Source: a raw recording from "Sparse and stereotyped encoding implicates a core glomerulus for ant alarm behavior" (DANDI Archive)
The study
The authors image odour-evoked calcium signals in the antennal lobe of living clonal raider ants (Ooceraea biroi) and ask how alarm pheromones are represented across glomeruli, and how alike this is between individuals. Alarm pheromones, general odorants and a paraffin oil control were tested.

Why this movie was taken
It is one of many recordings, from the unilateral alarm pheromone set, and was not chosen for what it shows. A worker 98-104 days into adulthood expresses GCaMP6s in olfactory sensory neurons (ObirOrco-QF2, 15xQUAS-GCaMP6s; the line also carries ie1-DsRed); the signal brightens as calcium rises. Right antennal lobe, two-photon; up is lateral, right is anterior, though the picture may be rotated or mirrored. The alarm pheromone 4-methyl-3-hexanol (12%) is given from 2.3 to 7.3 s. Left panel: fluorescence. Right panel: largest rise over the first two volumes, black 0% or less to white +245%; falls are not shown, and movement or depth drift can cause speckle, patches or bright edges. Maximum projection of 8 of 33 planes (35-140 µm deep), so depth is lost; sideways movement corrected per plane, bleaching not. 40 frames, about 1.2 s apart, 0 to 47.18 s; 0.385 µm per pixel.

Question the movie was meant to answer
Does fluorescence in the antennal lobe change around the odour pulse, and if so where, when and for how long?

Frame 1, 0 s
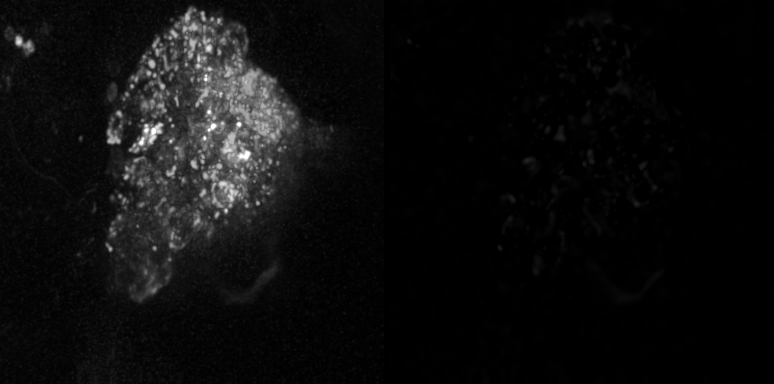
The antennal lobe is at rest, waiting for odour, and the labelled tissue is the axon endings of olfactory sensory neurons. Their cell bodies lie in the antenna, where odorant receptors paired with the co-receptor Orco turn odour binding into spikes. Their axons run through the antennal nerve into the lobe and end in glomeruli, about 500 in this species, where they contact projection neurons and local interneurons. In insects generally, neurons sharing a receptor converge on the same glomerulus, so each odour becomes a spatial pattern of active glomeruli. Spikes open presynaptic calcium channels, and GCaMP6s brightens as calcium enters, so this movie reports the lobe's input rather than its output.

The pulse of 4-methyl-3-hexanol, starting at 2.3 s, will test whether this alarm pheromone recruits few glomeruli or many. For now, resting GCaMP6s outlines the lobe as densely packed, rounded neuropil with many bright puncta. Those puncta probably reflect dense terminals or reporter accumulation, since resting brightness alone does not show firing. The change map holds only weak, scattered speckle that fills no whole glomerulus, as expected from noise or slight movement, although small spontaneous calcium fluctuations cannot be excluded.

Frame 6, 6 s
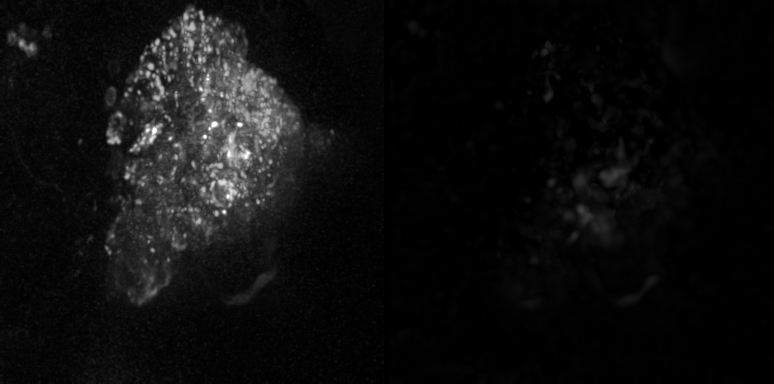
Sensory axon terminals in a limited part of the lobe are now probably taking up calcium, the first plausible response to 4-methyl-3-hexanol. Up to 5 s the change map holds little beyond faint haze and shifting speckle. At 6 s several soft patches appear together in the middle of the lobe, around the bright cluster of terminals and the ring-like glomerulus beside it, and the neuropil at the cluster brightens slightly. Most of the lobe, including the densely labelled region nearest the pale labelled extension, shows no comparable rise.

Patches this broad fit input to one or a few glomeruli better than the earlier speckle did, but they are weak and seen in one volume, so depth drift remains possible; a curved strip outside the lobe also flickers. If neural, the lag of about 3-4 s after nominal onset probably combines odour travel to the antenna, receptor recruitment and slow GCaMP6s kinetics. Persistence at the same sites would support a true response.

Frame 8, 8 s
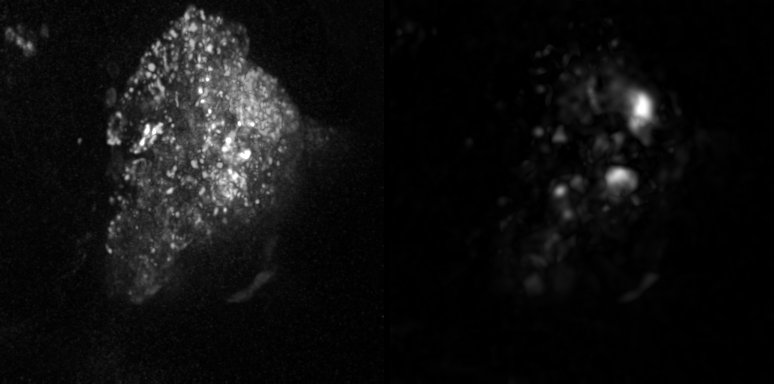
Sensory axon terminals in a few glomeruli are now strongly taking up calcium, making this a convincing response to 4-methyl-3-hexanol. The patch on the border of the ring-like glomerulus, on the side facing the bright cluster, persists from 6 s, sharpens at 7 s and brightens at 8 s. It lies over rounded neuropil there rather than over the ring's centre, so the responding glomerulus is probably a neighbour of the ring. A second focus, in the densely labelled region near the pale extension, emerges only at 7 s; by 8 s it is the stronger, and its core is already at the top of the map's scale. That region, quiet in the previous note, is therefore recruited about one volume later, perhaps because its receptor neurons are less sensitive or fire more gradually.

Each focus is compact, about 7 and 10 µm across, and most of the lobe stays dark, so the input looks sparse, though the projection may merge neighbouring glomeruli. Calcium is still high just after the nominal offset at 7.3 s, probably through lingering odour and slow GCaMP6s decay. The fine texture of the lobe also shifts by 8 s, suggesting depth movement, so the smaller scattered patches remain doubtful.

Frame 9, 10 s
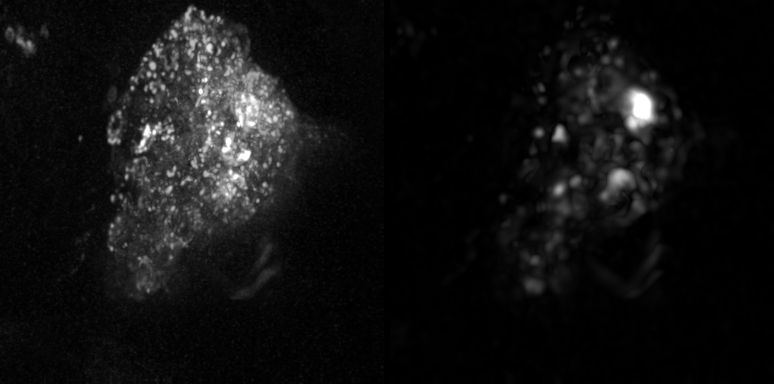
Calcium is still climbing in the sensory axon terminals of the glomerulus near the pale extension, about 2-3 s after the nominal end of the pulse. The core at the top of the map's scale grows about fivefold in area since 8 s, and the neuropil there is visibly brighter in the fluorescence itself, so the rise does not rest on the change map alone. A smaller patch on its border brightens with it, perhaps a neighbouring glomerulus or part of the same one. Continued firing to lingering odour, together with slow GCaMP6s kinetics, probably explains the late rise.

The focus on the border of the ring-like glomerulus instead dims and loses part of its outline. Its input may be adapting or ending sooner, but the lobe has also moved: faint patches and curved edges now cover much of it, and the strip outside the lobe has shifted and doubled. The dimming and the widespread weak signal, including the sharper small triangular patch, are therefore not secure evidence of decay or wider recruitment.

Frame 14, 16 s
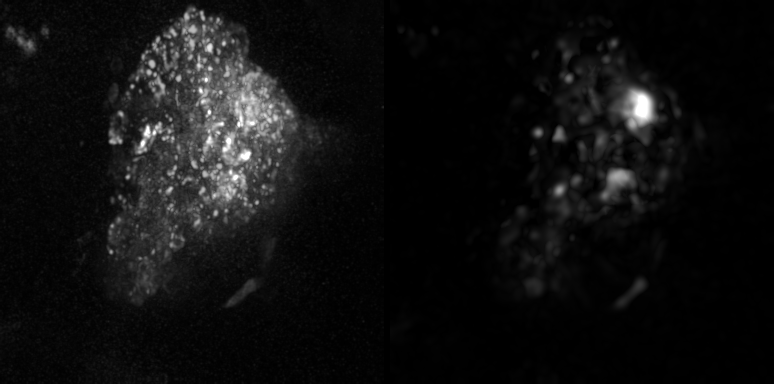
Sensory axon terminals in the same two glomeruli still hold raised calcium more than 8 s after the nominal end of the pulse, and the response is barely fading. Near the pale extension, the core at the top of the map's scale is smaller than at 10 s but shrinks and regrows from volume to volume, and the neuropil loses a little of its extra brightness; clipping at that limit may hide part of the decline. GCaMP6s decay alone would probably have lowered the signal more by now: in mouse sensory neurons single-spike signals decay with a time constant near 0.7 s (PMC5898788). The receptor neurons are therefore probably still firing, to lingering odour or through slow receptor deactivation.

The focus on the border of the ring-like glomerulus also persists, regaining strength at 12 and 15 s, so its dimming at 10 s was probably movement rather than early termination. Its shape changes as the strip outside the lobe shifts back and forth, which supports this. A weaker patch emerges between the two foci from 11 s and is clearest at 12-13 s; it may be a third glomerulus, though mottling still surrounds it. The small triangular patch has lost about a third of its strength since 10 s in an uneven course, so it could be fading input or displaced tissue.

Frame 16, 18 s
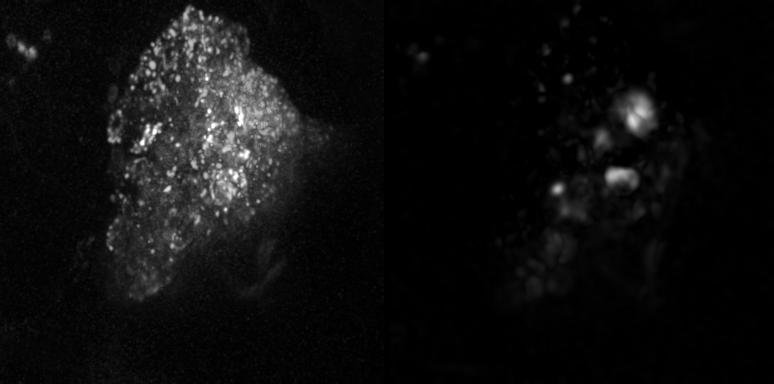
Calcium is falling in the sensory axon terminals of the glomerulus near the pale extension, almost 11 s after the nominal end of the pulse. Its focus drops below the map's limit by 17 s. Waning receptor firing probably contributes, but mottling across the lobe weakens by a similar fraction in the same volume, so part of the step may be tissue settling back toward its resting depth. By 18 s the focus is dimmer and split into two lobes. The lower lobe sits where the border patch appeared at 7-10 s, so two adjoining glomeruli, or one with uneven input, are possible, although the tissue has moved again.

The second focus, on the border of the ring-like glomerulus, holds its calcium through both volumes and takes a cleaner outline. The two inputs may therefore decay at different rates, perhaps because their receptors deactivate differently, although better alignment could exaggerate this.

The ring is visible again in the fluorescence, supporting a return toward the resting depth. Much of the speckle disappears with that shift, as does the triangular patch, which was therefore probably displacement. The patch between the two foci, first seen at 11-13 s, survives as a compact spot about 6 µm wide, making a third, weaker glomerular input plausible; a second trial of the same odour in this ant lights the same place. A small round spot nearer the ring also survives and may be genuine input.

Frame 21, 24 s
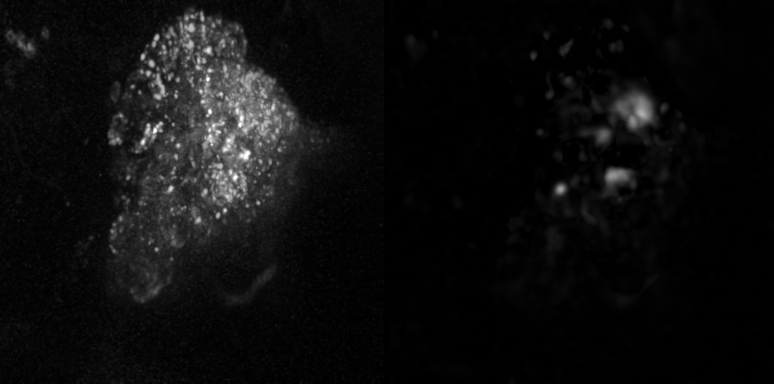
Calcium is draining slowly from the responding sensory axon terminals, yet both main glomeruli remain above baseline almost 17 s after the nominal end of the pulse. Since 18 s the focus near the pale extension has lost about a sixth of its signal and the one on the border of the ring-like glomerulus about a quarter, so this interval shows no clear difference in their decay. The second focus dips at 22 s and recovers by 23 s, so that dip was probably movement. Such a long tail fits low-level receptor firing better than GCaMP6s decay alone. Lingering odour could drive it, but fly receptor axons can also outlast sharply ended pulses (PMC5960692).

The split in the main focus recurs through 23 s, making real internal structure or two adjoining glomeruli more likely; it blurs at 24 s as the lobe's texture shifts.

The patch between the two foci persists in every volume and hardly fades, which strengthens the case for a third, weaker glomerular input. The small round spot fades slowly, as calcium would, but at about 4 µm it is nearer a punctum than a glomerulus in size, and it is absent in a second trial of this odour in the same ant, so its origin stays uncertain. Fresh speckle at 24 s accompanies the shift and is not convincing recruitment.

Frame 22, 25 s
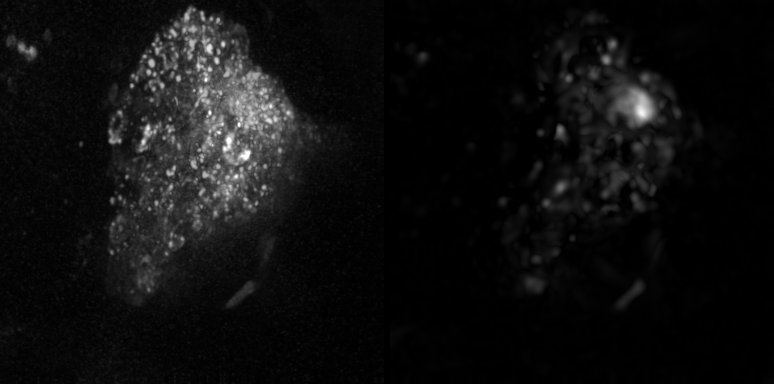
Sensory axon terminals in the glomerulus near the pale extension still hold raised calcium about 18 s after the nominal end of the pulse, but the lobe has moved sharply, so this volume says little about decay. The focus there survives and brightens along one margin, which makes its sustained input the best supported. Renewed firing is not needed to explain the brightening, because bright puncta change across the whole lobe and weak mottling appears even in neuropil that did not respond.

The second focus loses its compact shape, and the patch between the two foci is no longer distinct. Loss within a single volume, after such slow decline, fits tissue leaving the sampled depth better than sudden calcium clearance. The strip outside the lobe, which does not look neural, brightens too, and the triangular patch returns, both of which support movement.

The fluorescence shows the same shift: the ring-like glomerulus loses its outline, while the bright cluster of terminals opens into a curved band. That band is a different structure from the ring, so neuropil from another depth has probably come into view.

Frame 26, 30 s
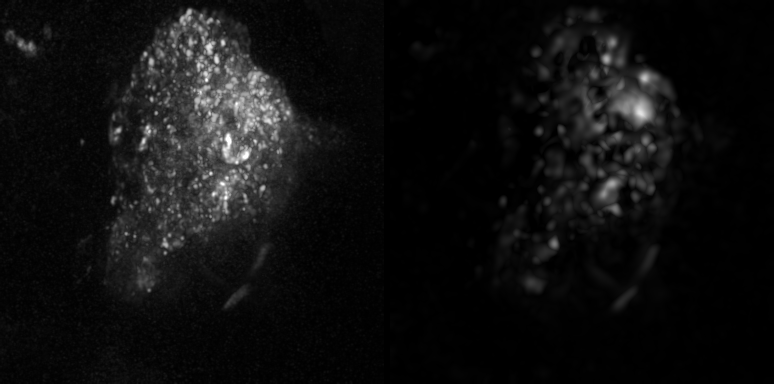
Sensory axon terminals in the glomerulus near the pale extension probably still hold raised calcium almost 23 s after the nominal end of the pulse. Its focus stays compact in every volume and fades by only about a tenth since 25 s, which is consistent with weak continued receptor firing, although the shift at 25 s means this level cannot be compared directly with the earlier decay.

The second focus returns strongly at 27 s, nearly vanishes at 28-29 s and returns at 30 s. The strip outside the lobe changes shape in step with it, so the glomerulus is probably moving in and out of the sampled depth, perhaps with muscle or haemolymph pumping, rather than firing in bursts. Its return supports displacement as the cause of the loss at 25 s. It comes back as a slanted patch about 4 µm from its earlier place, where the ring-like glomerulus is no longer recognisable, so it may be a different part of the same glomerulus or a neighbour carried into view. Residual calcium there is therefore less certain.

A small patch on the outer border of the main focus brightens by 30 s, but mottling grows across the lobe too, so drift is likelier than late recruitment.

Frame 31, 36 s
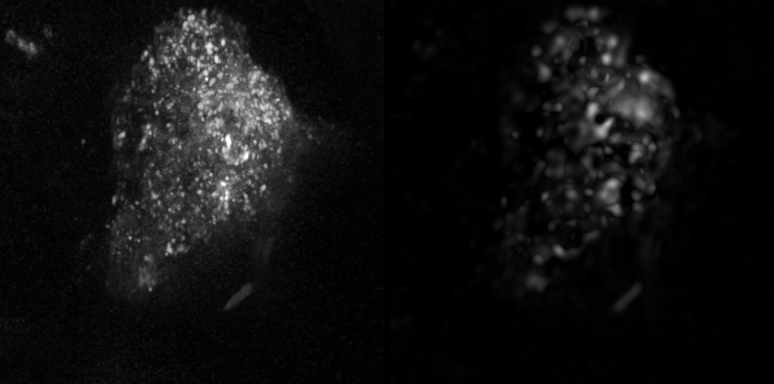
Calcium is still draining from the sensory axon terminals of the glomerulus near the pale extension, which remains above baseline almost 29 s after the nominal end of the pulse. Its focus keeps its place but weakens by about a quarter to a third since 30 s, while the mottling around it does not fade. Waning receptor firing probably drives the loss, although uncorrected bleaching may contribute.

The second patch again fades at 31-33 s, then returns at 34 s and stays through 36 s while the outside strip doubles and loses its upper part. That repeat supports tissue movement over bursts of firing. The neuropil there is now about as bright as before the odour, so the patch may reflect displacement as much as residual calcium.

At 36 s a forked patch around a dark gap, faintly outlined since about 29 s on the inner side of the main focus, sharpens strongly, together with a curved edge along the lobe margin. Its irregular shape and one-volume jump favour displaced puncta over late recruitment. The outer-border patch barely changes as the main focus fades, so lasting displacement remains likelier there.

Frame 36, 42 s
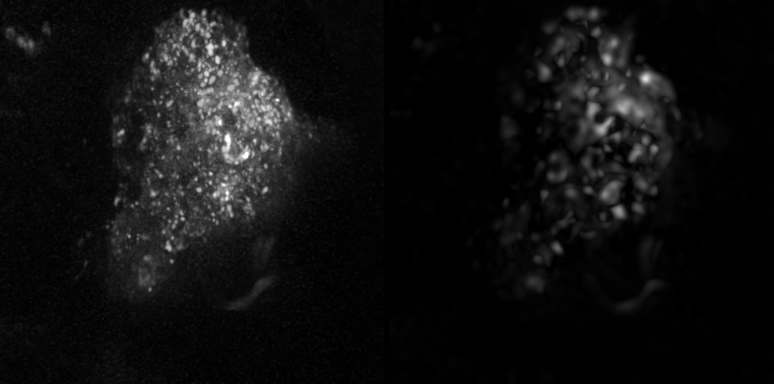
Sensory axon terminals near the pale extension probably still hold some raised calcium almost 35 s after the nominal end of the pulse, but no further clearance can be measured here. The focus dims at 39 and 41 s and recovers at 40 and 42 s, so volume-to-volume movement exceeds any decline. Its smooth, broad glow, unlike the surrounding mottling, still suggests weak residual input, although a changed depth could raise dense neuropil similarly.

The second patch stays compact, but by 42 s it lies about 8 µm from where the odour first lit the tissue, more than its own original width, and the neuropil at that first site is no brighter than before the pulse. It can no longer be taken as the same glomerulus holding calcium.

The forked patch fades at 38 s and then returns in the same place, so it outlasts a single volume. It shows no odour-like rise and decay, which still favours displaced puncta. The curved edge along the lobe margin breaks up after 36 s, as expected of displacement. The outer-border patch now outshines the main focus without tracking it, so it is not evidence of recruitment.

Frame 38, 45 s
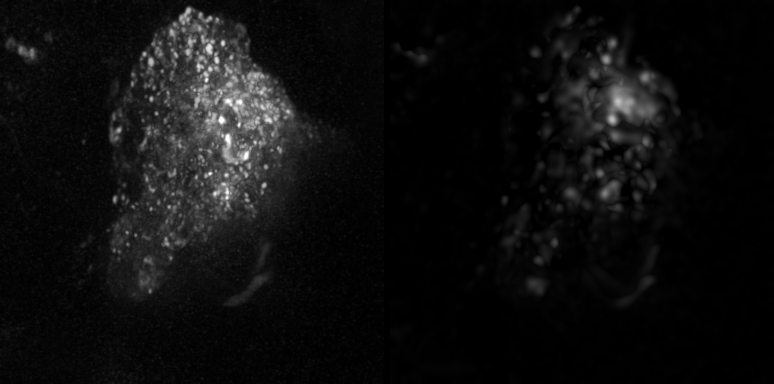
Sensory axon terminals near the pale extension may still hold raised calcium almost 38 s after the nominal end of the pulse. The focus weakens at 44 s amid heavy mottling, then a broad glow returns at 45 s. Its brightest part now lies about 9 µm further into the lobe, over neuropil that showed only a weak signal at the peak of the response, while the original core stays weak. A second burst of firing is unlikely, because puncta rearrange across the lobe and the outside strip changes shape in the same volume; displaced bright terminals explain the new maximum better. The mottling has thinned since 42 s, so tissue movement has probably improved the match to the resting depth, which leaves some residual input credible at the original site. The strip still registers as a change, however, so the match is incomplete and the size of the residue is uncertain.

The second patch remains compact and somewhat smaller, still away from its first position. The forked patch holds through 44 s, then disappears by 45 s as the tissue shifts, which strongly supports displaced puncta over late recruitment.

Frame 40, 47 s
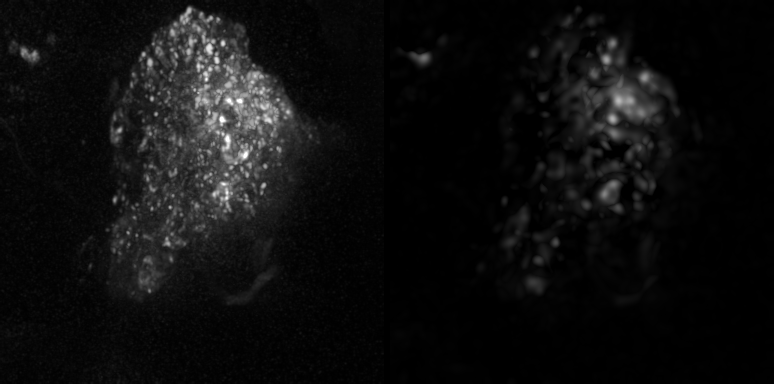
Sensory axon terminals near the pale extension may still hold a little raised calcium as the recording ends, almost 40 s after the nominal end of the pulse, so full recovery is never clearly seen. The glow keeps its inward-shifted place through 46 s and dims slightly by 47 s, a change no larger than earlier movement flicker. The second patch strengthens a little and becomes uneven, still away from where the odour first acted, where the neuropil is now no brighter than before the pulse. Fresh firing is an unlikely cause, because the strip outside the lobe fades and a separate bright object beyond the lobe's other side registers a stronger change in the same volume, pointing to tissue movement.

Over the whole movie, 4-methyl-3-hexanol drove strong input to two glomeruli and probably weaker input to a third between them. Calcium rose within seconds, peaked after nominal offset, then drained slowly over the next 15 s or so. Lingering odour or slow receptor deactivation probably sustains the tail, but depth movement from 25 s and uncorrected bleaching leave its late size uncertain.

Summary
Olfactory sensory neurons carry odour information from the antenna into the antennal lobe. Their axon terminals end in glomeruli, and calcium entering with spikes brightens GCaMP6s. At rest the lobe shows bright puncta but little change. After 4-methyl-3-hexanol starts at 2.3 s, weak patches appear at 6 s. By 8 s two compact glomerular foci are clear, one on the border of the ring-like glomerulus and a later, stronger one near the pale extension. The stronger focus already touches the map's limit at 8 s, is largest at 10 s, after the pulse has ended, and falls below the limit by 17 s. A weaker third patch emerges between them from 11 s and persists at 24 s with both foci, probably as a third glomerulus. The tail probably reflects lingering odour or slow receptor deactivation, since GCaMP6s decay alone seems too fast. From 25 s, tissue movement hides, restores and displaces the second focus and adds mottling. At 47 s changes still register near both sites, but they are displaced by about 8-9 µm from the original ones, so neither recovery nor a lasting response is shown.

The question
The movie answers partly. Fluorescence clearly rises after odour onset in two glomeruli, and probably a third, while most of the sampled lobe shows no convincing response. The 0 s frame shows the quiet baseline, 6-8 s the onset, 10 s the peak, and 16-24 s the slow decline, with the strongest focus falling to about half its peak by 21-24 s. The location near the pale extension is secure because the neuropil there also brightens by roughly half in the fluorescence itself. A second trial of the same odour in this ant lights the same three places. In this ant a different alarm pheromone, 6-methyl-5-hepten-2-one at 0.75%, gives movement mottling but no comparable focus at the two main sites, so movement alone is an unlikely cause. Duration is less certain: the response lasts at least until about 24 s, but the 36 and 47 s frames mix any residue with displaced tissue. In another ant given the same dose the strongest focus sinks into the background by about 25 s. With no paraffin oil control and only 8 of 33 planes, odour specificity and the full glomerular count stay open, although sparse input fits earlier work on related alarm pheromones in this species (PMC11265976).

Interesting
1. The two main glomeruli differ in onset. The focus on the ring's border appears about one volume earlier, while the stronger one starts later. Their receptors may differ in sensitivity. Their decay is not clearly different, since both have lost about half their peak signal by 24 s. Confidence is low to moderate, given 1.2 s sampling, map clipping and movement. Faster single-plane imaging across concentrations, with odour delivery measured by a photoionisation detector, would test this and whether lingering odour sustains the tail.

2. The main focus splits into two lobes from 18 to 23 s. It could be two adjoining glomeruli or one with uneven input. A second trial in this ant shows the same two lobes from 8 s, one fading faster than the other. Confidence is high that the structure is real, low to moderate that it is two glomeruli. Unprojected planes and anatomical staining of glomerular borders would separate these.

3. The lobe and the strip outside it shift together repeatedly. Muscle activity or haemolymph pumping could move the brain. Confidence is high for movement, low for its cause. Fast imaging of the calcium-independent DsRed, if visible here, alongside heart and muscle recordings would test it.

